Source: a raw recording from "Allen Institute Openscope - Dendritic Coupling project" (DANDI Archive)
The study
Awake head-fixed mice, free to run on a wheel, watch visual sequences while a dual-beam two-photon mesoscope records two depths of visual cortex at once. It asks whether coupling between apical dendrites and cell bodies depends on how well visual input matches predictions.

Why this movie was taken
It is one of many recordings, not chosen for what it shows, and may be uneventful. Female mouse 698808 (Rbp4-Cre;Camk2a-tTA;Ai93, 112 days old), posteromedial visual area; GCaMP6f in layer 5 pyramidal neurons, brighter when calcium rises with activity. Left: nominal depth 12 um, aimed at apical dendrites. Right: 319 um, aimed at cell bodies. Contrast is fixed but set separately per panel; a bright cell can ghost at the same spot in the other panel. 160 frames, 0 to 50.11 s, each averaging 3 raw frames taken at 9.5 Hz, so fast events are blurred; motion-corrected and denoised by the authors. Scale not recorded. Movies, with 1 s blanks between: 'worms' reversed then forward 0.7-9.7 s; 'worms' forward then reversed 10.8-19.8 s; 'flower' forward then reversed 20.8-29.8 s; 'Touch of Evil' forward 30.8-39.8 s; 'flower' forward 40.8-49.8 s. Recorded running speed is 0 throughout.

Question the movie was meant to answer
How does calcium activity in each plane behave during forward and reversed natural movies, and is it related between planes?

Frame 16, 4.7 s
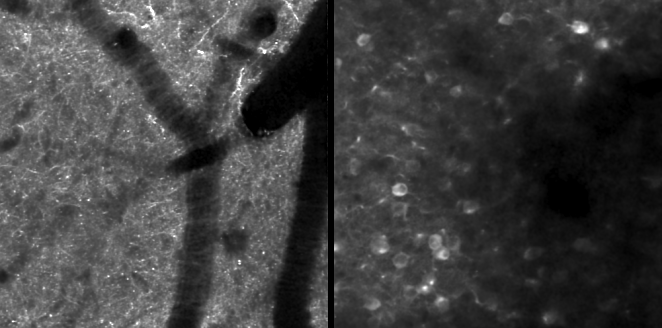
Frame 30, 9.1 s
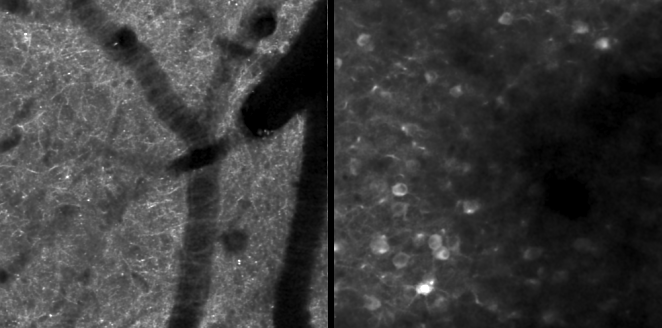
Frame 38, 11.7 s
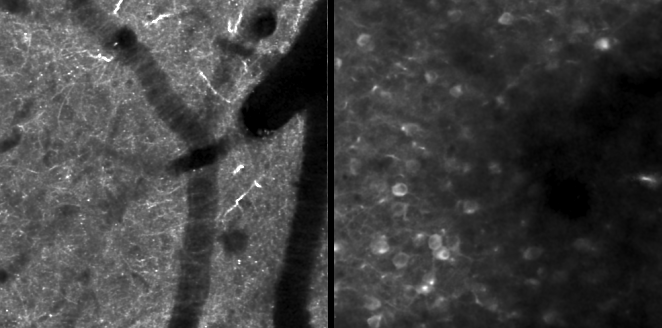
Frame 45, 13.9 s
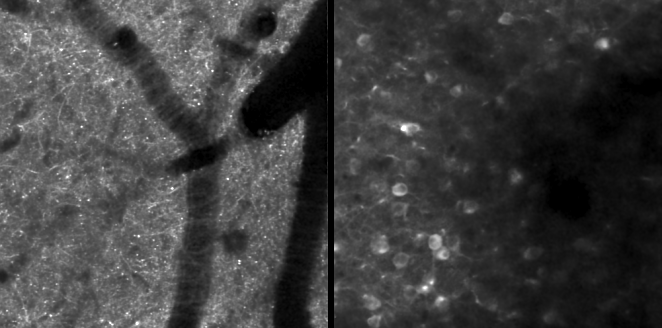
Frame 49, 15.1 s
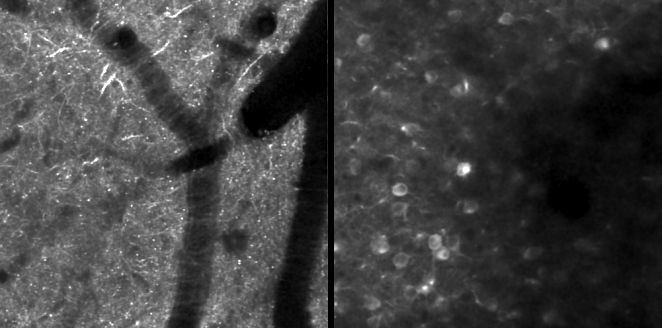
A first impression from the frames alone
One deep process rises with different subsets of the same layer 1 branches. Seen: the same short deep process rises at 4.7, 41.9 and 47.0 s, but only part of the branch set, between the vessel arms, lights at 4.7 s, whereas long branches on both sides of the vessel light at 41.9 and 47.0 s. Inference: if this is one neuron, its tuft is engaged to different extents in different events, so coupling could vary branch by branch. The alternative is two or more tufts sharing input, with only one owning the deep process.

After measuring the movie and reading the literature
One event leaves part of a tuft dark
In one of three clear events of a deep nerve-cell process, a group of surface branches stayed dark while most linked branches lit, although that group lit in the other two events and in both events two days later.

A small bright process in the deep plane, probably a dendritic trunk in cross-section (inference), rises at 4.7, 41.9 and 47.0 s in the same place to within about 1.5 pixels. Many layer 1 branches light with it at 41.9 and 47.0 s. At 4.7 s most of these light again at about half size, but those left of the upper-left vessel are nearly silent. The reader's observation holds for 1 of 3 clear events. A few lit pieces lie at or over the vessel, and two short segments between the arms also drop out.

Because the silent group was first chosen by eye, the branches were redefined from a movie of the same field two days later. In frame 16, 6 of 7 left segments fall below a quarter of the event's median, against 4 of 30 others, and a search-corrected test gives p=0.015. The next frame gives p=0.07, and a faint event at 27.4 s shows nothing significant. I therefore claim one dropout, not a rule for weak events.

Do the branches share a cell? The left group lights strongly with the deep process in 4 of 4 strong events over two days, two in each movie. No deep object in view fits a second owner in all four. But no trunk was traced, parts of the left group brighten a little without the deep process, other cells join the strong events, and a brightness step along the upper branch could be two dendrites meeting. One tuft is about 60% likely, two co-active cells about 28%.

The loss is not plainly a detection limit. On the flanks of strong events at similar dimness, the left group keeps 0.63-0.91 of the others' signal, against 0.08 at 4.7 s. The published denoising and three-frame averaging could still have removed a weak signal, and flank frames are helped by bright neighbours. Position and texture were normal. The deep signal summed over two frames was almost that of the 41.9 s event, though the tuft signal was half.

The nearest opened paper finds that layer 5 tuft events in awake visual cortex are almost always tuft-wide, with under 3% branch-specific and those mostly the smallest (PMC6974354). One partial event fits that known kind. What is new is only the example: a contiguous branch group missing while its neighbours keep half amplitude. Cause and cell identity are untested. Raw 9.5 Hz data from full sessions, plotting left-group size against deep size and tracing the branches, would separate graded failure, a gated group and two cells.

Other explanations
Two neurons, D's tuft and a left tuft, co-firing in 4 of 4 strong events (about 28%). For: strong events come with other active cells; the left group lies near the field edge, so its trunk may be outside; partial left activity without D; the step at x=100-105; faint deep spots at (105,46) and (109,82) rise at 41.9 and 47.0 s but not at 4.7 s. Against: two days later the first rises only after D in frames 102-103 and not at 144, and the second is weak and slow at 144. A soma at (134,169) joins D at 4.7 and 41.9 s and in both later events but not at 47.0 s (0.06), so it owns neither set consistently.

Denoising, averaging or excerpting (about 9%). The authors' denoiser uses information beyond a single frame in most such methods (general knowledge; its settings were not in the record), and could erase weak signal in dim branches; 3-frame averaging halves a short event split over two frames. For: flank frames borrow support from strong neighbours, so the amplitude control is imperfect. Against: similar-sized signal survives in other branches in the same frames. The 50 s excerpt makes a single dropout impossible to rate.

Focus shift, vessel shading or display scaling (about 3%): texture and lateral position are normal, gamma was undone.

Crosstalk between panels: D has no matching layer 1 shape at its spot, so unlikely (inference).

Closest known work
Nearest: PMC6974354 (opened). Awake V1 layer 5 tufts: branches correlate at r=0.92, under 3% of transients are branch-specific, mostly the smallest; most were also seen in the trunk, and signals are lost with distance from the soma. Same: strong events across the tuft, loss in a smaller tuft event with the deep process active. Left as new: only the case itself, in PM, where a contiguous branch group is missing while others keep about half amplitude and deep signal is near that of a full event.

PMC6821494 (opened): motor cortex; most events global, rare branch-specific activity commoner in layer 5 tufts, mainly sustained or independent activity rather than dropout; notes that local modulation during global events is not excluded.

PMC8979587 (opened): layer 2/3 cells; back-propagating spikes fail to evoke calcium in some branches but not in sisters. Different cell type and preparation.

Beaulieu-Laroche 2019 and Cichon and Gan 2015 were met only as citations.

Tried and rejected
Circular branch choice: addressed with branches from the other day and a search-corrected cluster test; the dropout stays in frame 16 (p=0.015), is weaker in 17 (p=0.07), and is not shown at 27.4 s (p=0.21). The same test also gives p=0.037-0.045 for mild clusters elsewhere (minimum 0.60-0.70, no segment lost) in later frames 102, 143 and 144, so modest unevenness is common and the p value alone is not decisive; the size of the loss (0.15-0.19) is what differs.

Uniform scaling: rejected at 4.7 s, but not only for the left group. Pure detection floor: not supported by flank frames, with the denoiser caveat. Focus or motion: not supported. Second deep owner: none fits all four strong events within the field. Search across all movies: uninformative, because branches present in about 60% of events mix unrelated tufts. Common pattern of weak events: not found (rho 0.11, p=0.63). Pixel patterns among the other branches correlate only 0.31-0.57 between frame 16 and full events here, and 0.18-0.89 among full events, so they do not prove one cell.

